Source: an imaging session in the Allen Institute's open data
# A few cells listen to many neighbours in upper motor cortex, while the neuron meant to earn water fades

When a few excitatory neurons in this patch of mouse motor cortex were made to fire, almost none of the cells beyond their immediate neighbours joined in. Most within 200 µm became briefly quieter. The exceptions were about 3% of the active neurons, and these responded strongly to most of the stimulated sites around them, some from 300 µm away. They behave like inhibitory interneurons that pool local excitation and hand it back as suppression, although no marker confirms their identity.

The same session holds a collapse in performance. The mouse could draw a water spout towards itself by activating one chosen neuron. That neuron grew less active while the spout became about three times harder to move, and a run of 56 rewards gave way to frequent misses. Early success had demanded little of the cell, because the spout arrived even when it produced no bursts.

## The circuit and the experiment

Layer 2/3 of motor cortex contains sparsely firing excitatory pyramidal cells and a minority of inhibitory interneurons. The cells described here lay near the top of that layer, 140 µm deep in the primary motor cortex of a female mouse nearly nine months old. The session was logged as her 25th. A virus supplied the calcium indicator GCaMP8s to neurons of any type, while a genetic driver (Slc17a6-Cre) directed the light-gated channel ChRmine, with a second indicator, to glutamate-releasing cells. Light should therefore excite one class of neuron while the microscope watched both, at 58 frames per second.

The field held 450 clearly active neurons. Responses are given as percentage changes from a cell's resting fluorescence. A "burst" means a large calcium transient, at least 80% above rest and well clear of the noise. Distances are approximate: the recorded scale would make cell bodies an implausible 27 µm wide, so I have halved it.

The circuit was mapped before and after the task. About once a second, a laser stimulated one of 50 target cells for 92 ms. Forty-eight sites gave usable data, with about 30 repeats each. At 42 of them the intended cell responded on most trials, with a median rise of about 260%. Stimulation was not perfectly confined. Some 42% of ordinary cells within 10–25 µm also responded, so a "site" means a target and typically one or two visible neighbours.

The task lasted 12.5 minutes and 76 trials. After a tone, the fluorescence of one "conditioned neuron" set the speed of a motorised spout, which had ten seconds to come within reach of the tongue. In the published design, the whiskers sense its approach, and after a reward the next trial waits for the neuron to fall quiet. Daie and colleagues (2026, bioRxiv preprint) report that mice usually raise the conditioned neuron's activity within minutes, and that local connectivity changes with learning. Task timings here allow for a 0.3-second offset between the imaging and behavioural clocks, revealed by the jolt each spout step gave the image.

## Three per cent of the cells show nearly all the distant excitation

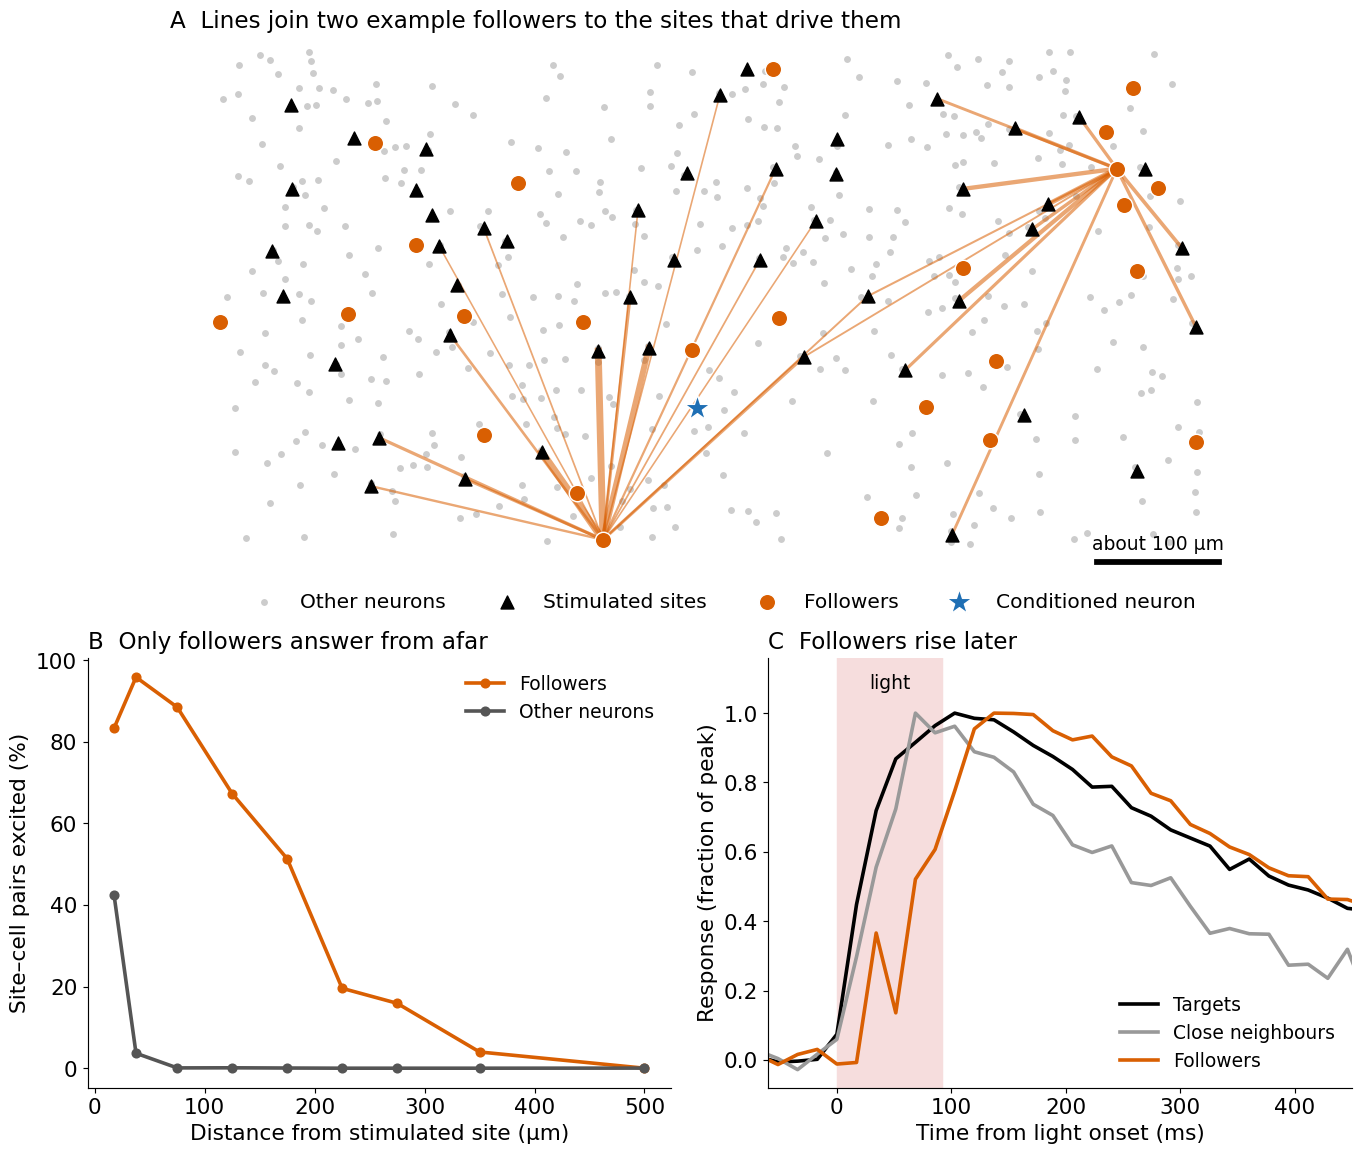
Beyond 50 µm, past the reach of obvious stray light, stimulation produced 149 clear excitatory responses among about 21,000 site–cell pairs. Thirteen of the 450 neurons accounted for 144 of them. Of the remaining 437 cells, 432 responded to no distant site at all. Twelve fainter cells, outside the main 450, behaved like the thirteen. I call these 25 cells followers, meaning cells excited by at least three distant sites.

Followers were scattered across the field, and each listened to its own neighbourhood (panel A). They responded to 88% of sites at 50–100 µm, 51% at 150–200 µm and 20% at 200–250 µm (panel B). Other neurons responded in just 4 of 5,793 pairs between 50 and 200 µm. The median follower answered ten sites, with a typical rise of 65%, about a quarter of a target's own response. Nearly every site recruited at least one follower, and typically five.

Chance does not produce this. Shuffling the site labels left 20 to 30 responses in place of 149, and sham stimulus times left only a handful. Cells picked from the first mapping alone responded again in the second.

Followers thus carry a coarse map of where the cortex has just been active. Thirteen that lay clear of every beam identified which of the 48 sites had been stimulated on about a quarter of held-out trials, against 2% by chance. Some 200 ordinary cells, equally clear of the beams, together reached only about 6%. The likely basis is strong, convergent input from nearby pyramidal cells onto one cell type. Connections between pyramidal cells may be plentiful too, but too weak to evoke the spikes that calcium imaging detects.

## Followers respond late and fluctuate together

Targets reached half their peak a median of 23 ms after the light came on. Followers took 65 ms and peaked at about 150 ms, well after the light had ended (panel C). Small responses are not simply slower: close neighbours with responses of the same size, presumably lit directly, took about 30 ms. These timings are coarse, since a frame lasts 17 ms and the laser disturbs the image. The delay suggests input that must build up over several spikes, though slower calcium signals in followers could also produce it.

Followers also acted as a group when nothing was stimulated. Pairs of the thirteen bright followers had a median correlation of 0.31 during the task and 0.43 at rest. Other cells with comparable signal quality had correlations of 0.02 or less. The coupling survived removal of the background glow from surrounding fibres and of the population average, and it extended to pairs more than 400 µm apart.

Other work offers two candidate identities. In living mice, single pyramidal spikes can fire parvalbumin interneurons with precise timing, while having little effect on somatostatin interneurons or other pyramidal cells (Jouhanneau and colleagues, 2018, Nature Communications). Rapid trains from one pyramidal cell recruit somatostatin-containing Martinotti cells, whose inputs strengthen from spike to spike and which deliver delayed inhibition to neighbours (Obermayer and colleagues, 2018, Nature Communications). My guess, from the delay, is that the followers are somatostatin cells.

One result does not help this reading. From trial to trial, a larger target response barely predicted a larger follower response (correlation 0.05), and sites with stronger targets drove followers no harder. The targets may have been near saturation, or cells beside, above and below them may have supplied much of the drive. Every site excited some cell, so there was no test of light alone. Direct stimulation of followers' dendrites is therefore not excluded, though it fits the delay poorly.

## The rest of the neighbourhood is suppressed

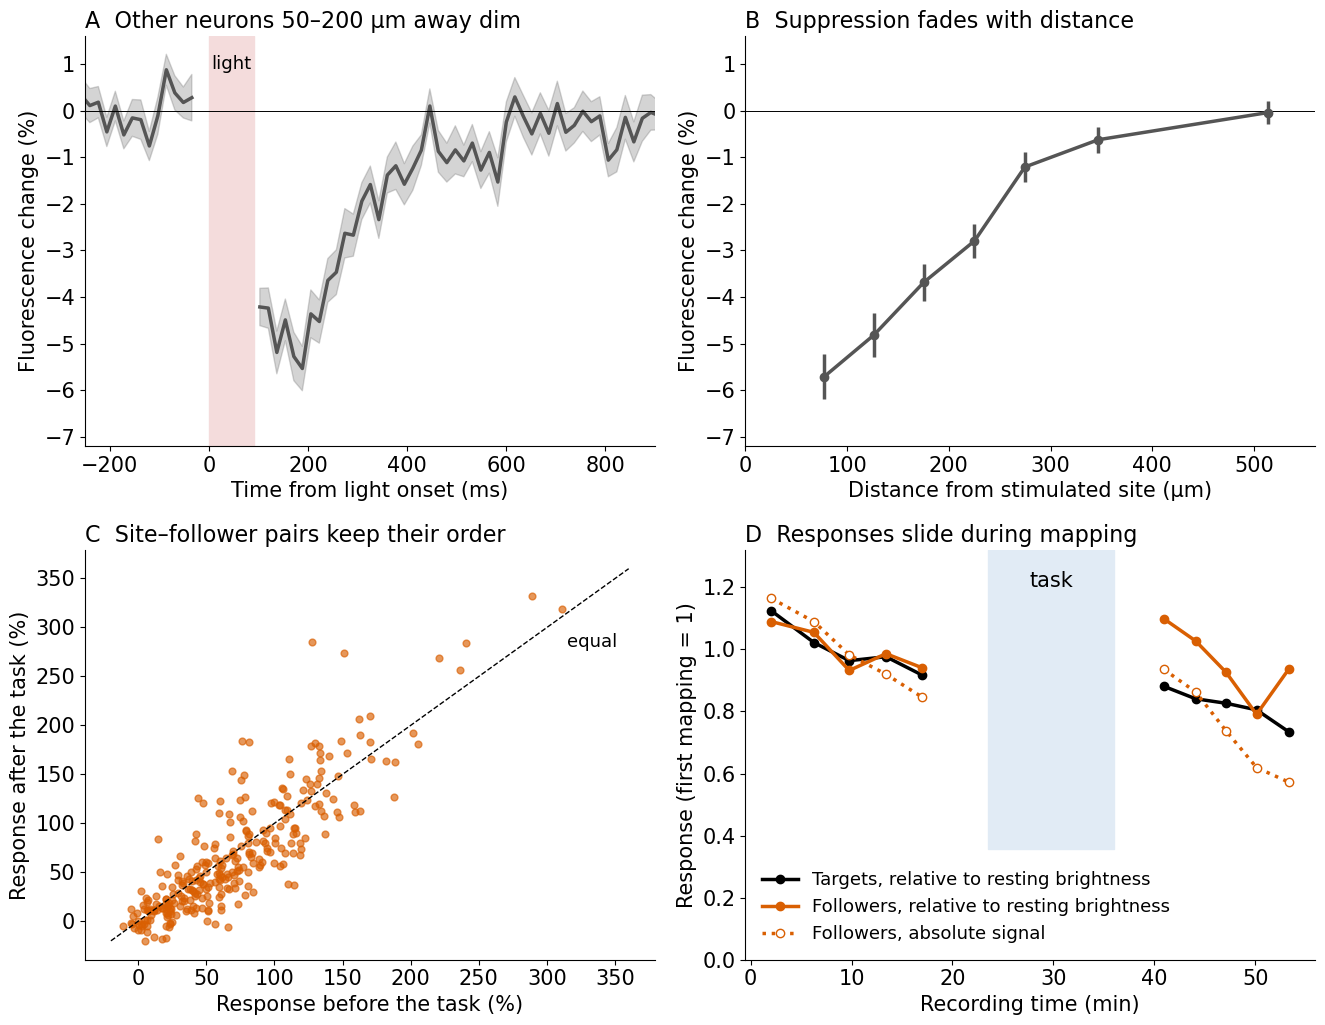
Ordinary neurons 50–200 µm from a stimulated site dimmed by about 5% on average. The dip appeared around all 48 sites, and 86% of cells leaned in that direction. It was deepest 140–190 ms after light onset and had largely gone by 450 ms (panel A). It measured about 6% at 50–100 µm, had halved by 200–250 µm, and vanished beyond 400 µm (panel B). Its reach was thus similar to the range over which followers were recruited.

The dip behaves like lost firing. The quarter of cells that were most active at rest dimmed by 7.4%, and the least active quarter by 2.4%. Cell bodies dimmed proportionally about six times more than the tissue around them. The dip was present without background correction and was unrelated to the size of the laser's flash in the image.

Sites that drove followers harder produced deeper suppression (rank correlation about 0.4). The same held weakly between repeats at one site (0.13). The probable circuit has two synapses: pyramidal cells excite followers, and followers inhibit the surrounding pyramidal cells. Single-cell stimulation also reveals suppression in visual cortex, and models reproduce it only when excitation of interneurons is strong (Sadeh and Clopath, 2020, PNAS).

Followers need not be the only source. Other interneurons, whose spikes give little calcium signal, could carry much of the inhibition.

## The map keeps its shape across the task

Particular sites drove particular followers, and these preferences outlasted the task (panel C). Across about 300 site–follower pairs, responses before and after correlated at 0.87. With the effect of distance removed, the figure was 0.85, close to the 0.88 obtained between alternate trials. Proximity alone therefore does not set the strength of a link, and little of the pattern changed.

Strength changed modestly. Targets responded 18% less in the second mapping. Followers gave about 25% less signal, but their resting brightness had fallen almost as much, so relative to rest their responses shrank by 10% or less. Suppression barely changed. The losses accumulated during stimulation, and follower responses recovered somewhat across the task (panel D). Followers near the conditioned neuron changed no differently from distant ones. Nothing here points to plasticity caused by the task.

Adaptation over seconds was slight. A target stimulated again within 20 seconds gave over 90% of its usual response. The targets' slow decline may reflect desensitisation of the light-gated channel. The optics could contribute, since the image dimmed by a tenth or more late in each mapping. Ordinary cells were on average as bright in the second mapping as in the first, so the followers' dimming may mean less background firing, or a slight shift of focus.

## The conditioned neuron fades

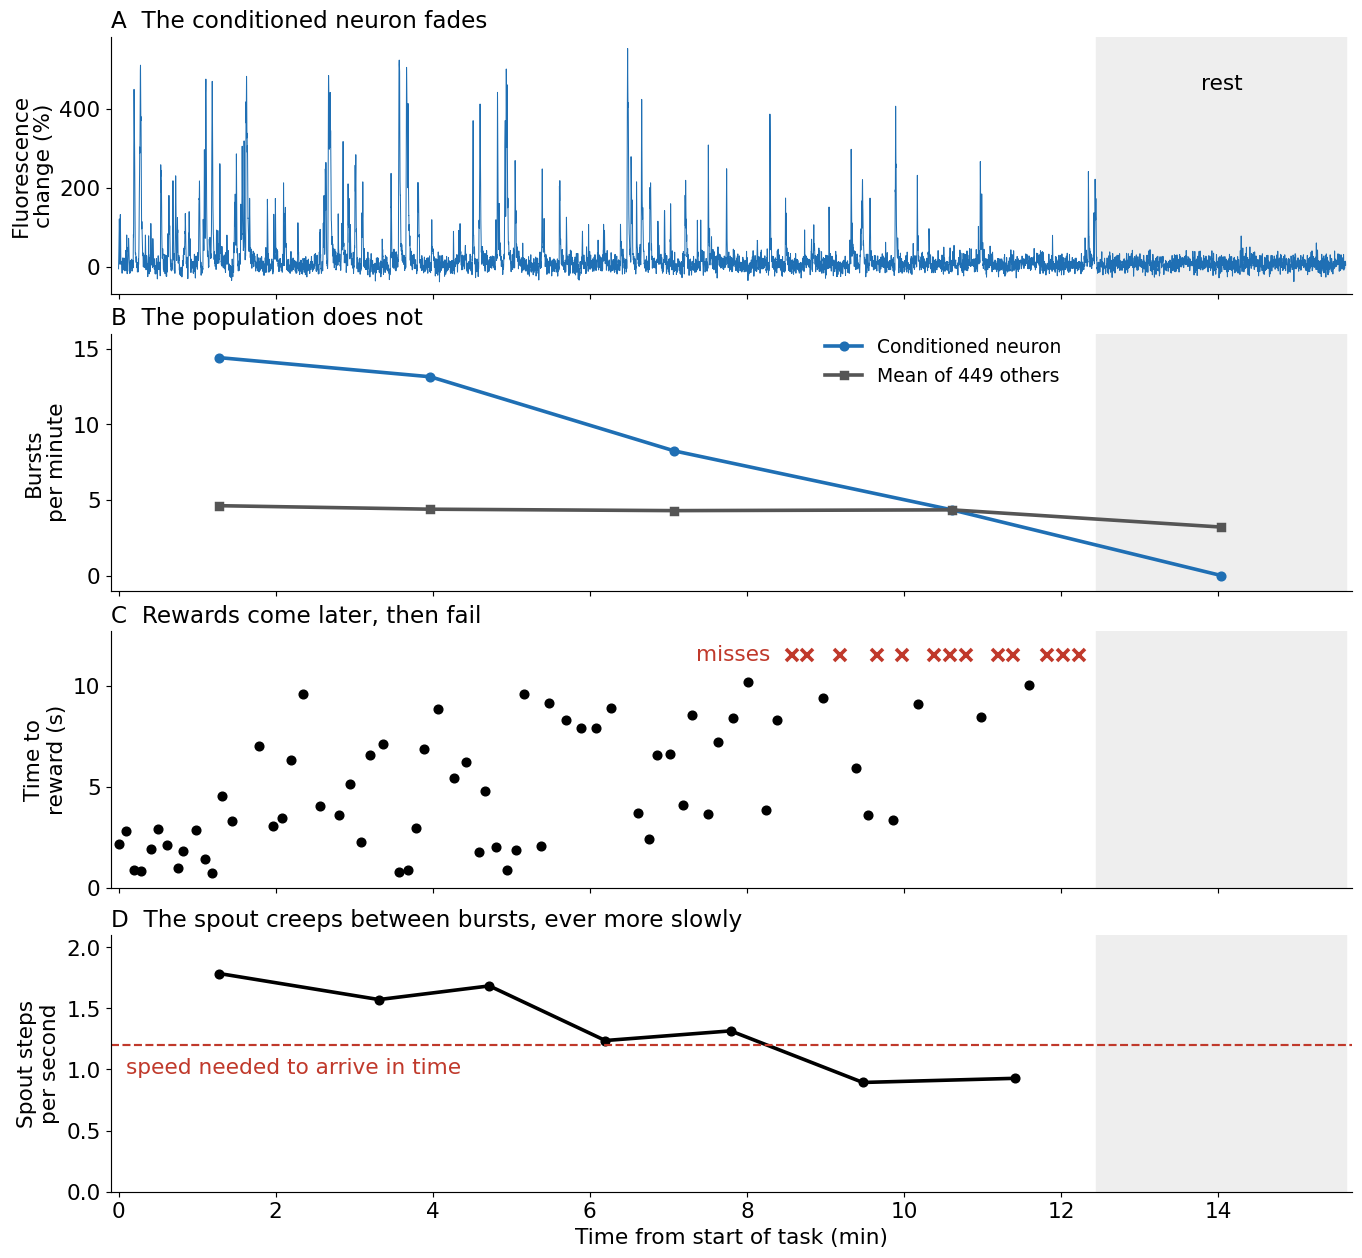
The conditioned neuron did control the spout. Its bursts preceded runs of spout movement by about 0.4 seconds, near the half-second delay reported for this apparatus. Trials with more activity ended sooner (rank correlation −0.81).

But its burst rate fell through the four quarters of the trials, from 14.4 per minute to 13.2, 8.3 and 4.3 (panels A and B). In three minutes of rest afterwards it produced no bursts. The other neurons averaged between 4.3 and 4.6 bursts per minute throughout the task. Only 12 of 258 other frequently active cells declined as steeply. As the neuron faded and the spout slowed, the median wait for water lengthened from 2.8 seconds in the first quarter to 7.9 in the third, and the mouse missed 13 of the last 20 trials (panel C).

The cell had neither drifted out of focus nor died. Its resting brightness was the same at both ends of the task, to within about 1%, and it produced occasional full-sized bursts during the second mapping. Nor had the mouse stopped wanting water. She still licked within about a tenth of a second of the spout's arrival, at about nine licks per second. Follower activity stayed level, so there is no sign that growing inhibition from these cells was responsible.

The neuron never became tied to the trial. It showed no reliable response to the tone, and it burst about as often while waiting between trials as during them (about nine times per minute). All seven rewards won in under a second came when a burst was already under way at the start of the trial.

Before the task the cell had burst roughly 3 to 10 times per minute, so much of the fade was the loss of an initial elevation. That elevation could have been a practised strategy that the mouse abandoned. My guess is that the cell shared in an early state of arousal or effort that wore off. The population's activity within trials also fell, by over a quarter, although at least half of that came from longer trials diluting its peaks at the tone and reward. Neither pupil nor body movement was available to test the idea.

## Early rewards did not require a burst

The spout needed 13 steps to arrive, and it crept forward even between bursts (panel D). In the published design, movement begins whenever fluorescence exceeds its resting median, so noise and small fluctuations can supply steps. A creep of about 1.2 steps per second was enough to meet the deadline.

During the first 56 trials the spout crept at 1.5 steps per second, and all seven trials without a burst were rewarded. During the last 20 it crept at 0.9, and only one of nine such trials was rewarded. The spout's movement per unit of fluorescence fell roughly threefold over the task, apparently in three drops near trials 11, 40 and 57. The misses began with the last drop, when the creep became too slow. Such abrupt changes suggest that the task was made harder, although no change of setting was recorded.

The collapse in performance therefore had two causes: a quieter neuron and a less generous spout. For the first eight and a half minutes, bursts made water come sooner but hardly decided whether it came. That may explain why the neuron's early activity was not sustained, since there was little difference between success and failure to reinforce. One session cannot establish this.

## The population peaks with the first licks, then falls quiet

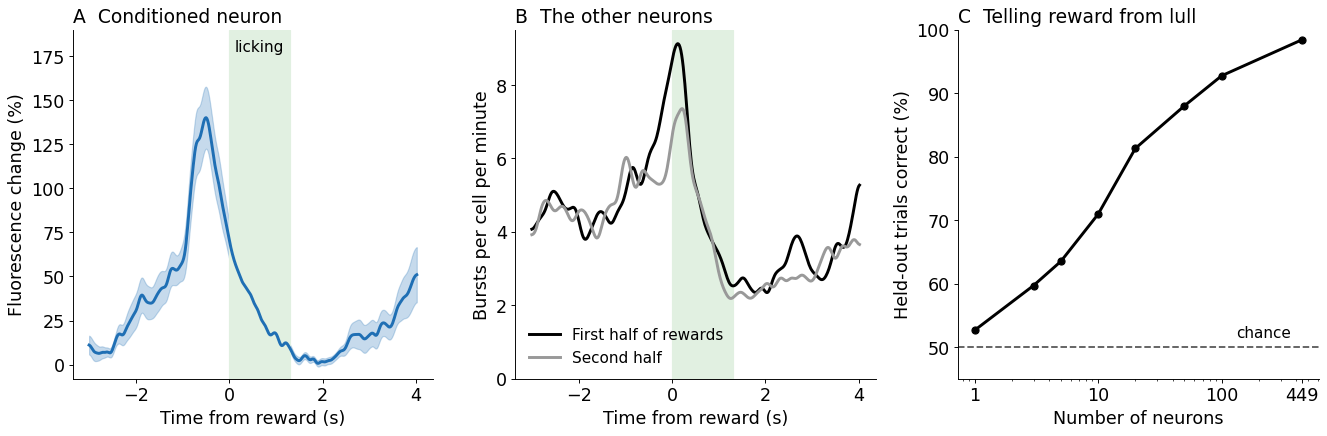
The conditioned neuron peaked about half a second before reward, as the task's design dictates (panel A). The surrounding population built up as the spout approached and peaked with the first licks, 0.1–0.2 seconds after reward (panel B). It rose from a task average of 4.4 bursts per cell per minute to 7.0 in the second around reward, then fell to 2.7 between 0.8 and 2.3 seconds afterwards. The fall occurred on 62 of 63 rewards. It persisted late in the task and did not appear when trials ended in a miss. The next tone lifted the rate again, from 3.5 to 5.4.

The conditioned neuron shared the lull completely. It produced no bursts in 93 seconds of such periods, where its average rate predicts 15. The population's peak, by contrast, did not depend on it, and was nearly as high (6.7) when the spout crept in unaided.

Of about 250 neurons that burst often enough to test, 33 increased their rate at the tone and 74 around reward. In the lull, 82 decreased it and only a handful increased it. About 40% showed no detectable relation to the task, but these burst less often, so weak relations could be missed. These counts rest on large bursts, because smaller signals could not be cleanly separated from tissue movement.

The signal was spread thinly across cells. Bursts from one randomly chosen neuron distinguished the second around reward from the lull on 53% of held-out trials. Ten neurons reached 71%, fifty reached 87% and a hundred reached 92% (panel C).

The peak probably mixes the sensation of the approaching spout with the movements that begin drinking. The lull is deepest just after licking stops, and may reflect the withdrawal of that drive. Inhibition might contribute: most bright followers brightened, by about a quarter, as the other cells fell quiet.

## What this session adds

In this one mouse, firing a few upper-layer excitatory cells had two visible consequences: strong, delayed excitation of a small group of cells, and a few hundred milliseconds of suppression across the surrounding 300 µm. That pattern changed little across a task that left no lasting rise in the conditioned neuron's activity. That followers are somatostatin interneurons, and that they cause the suppression, remain hypotheses. Labelling those cells and silencing them during the same stimulation would test both.

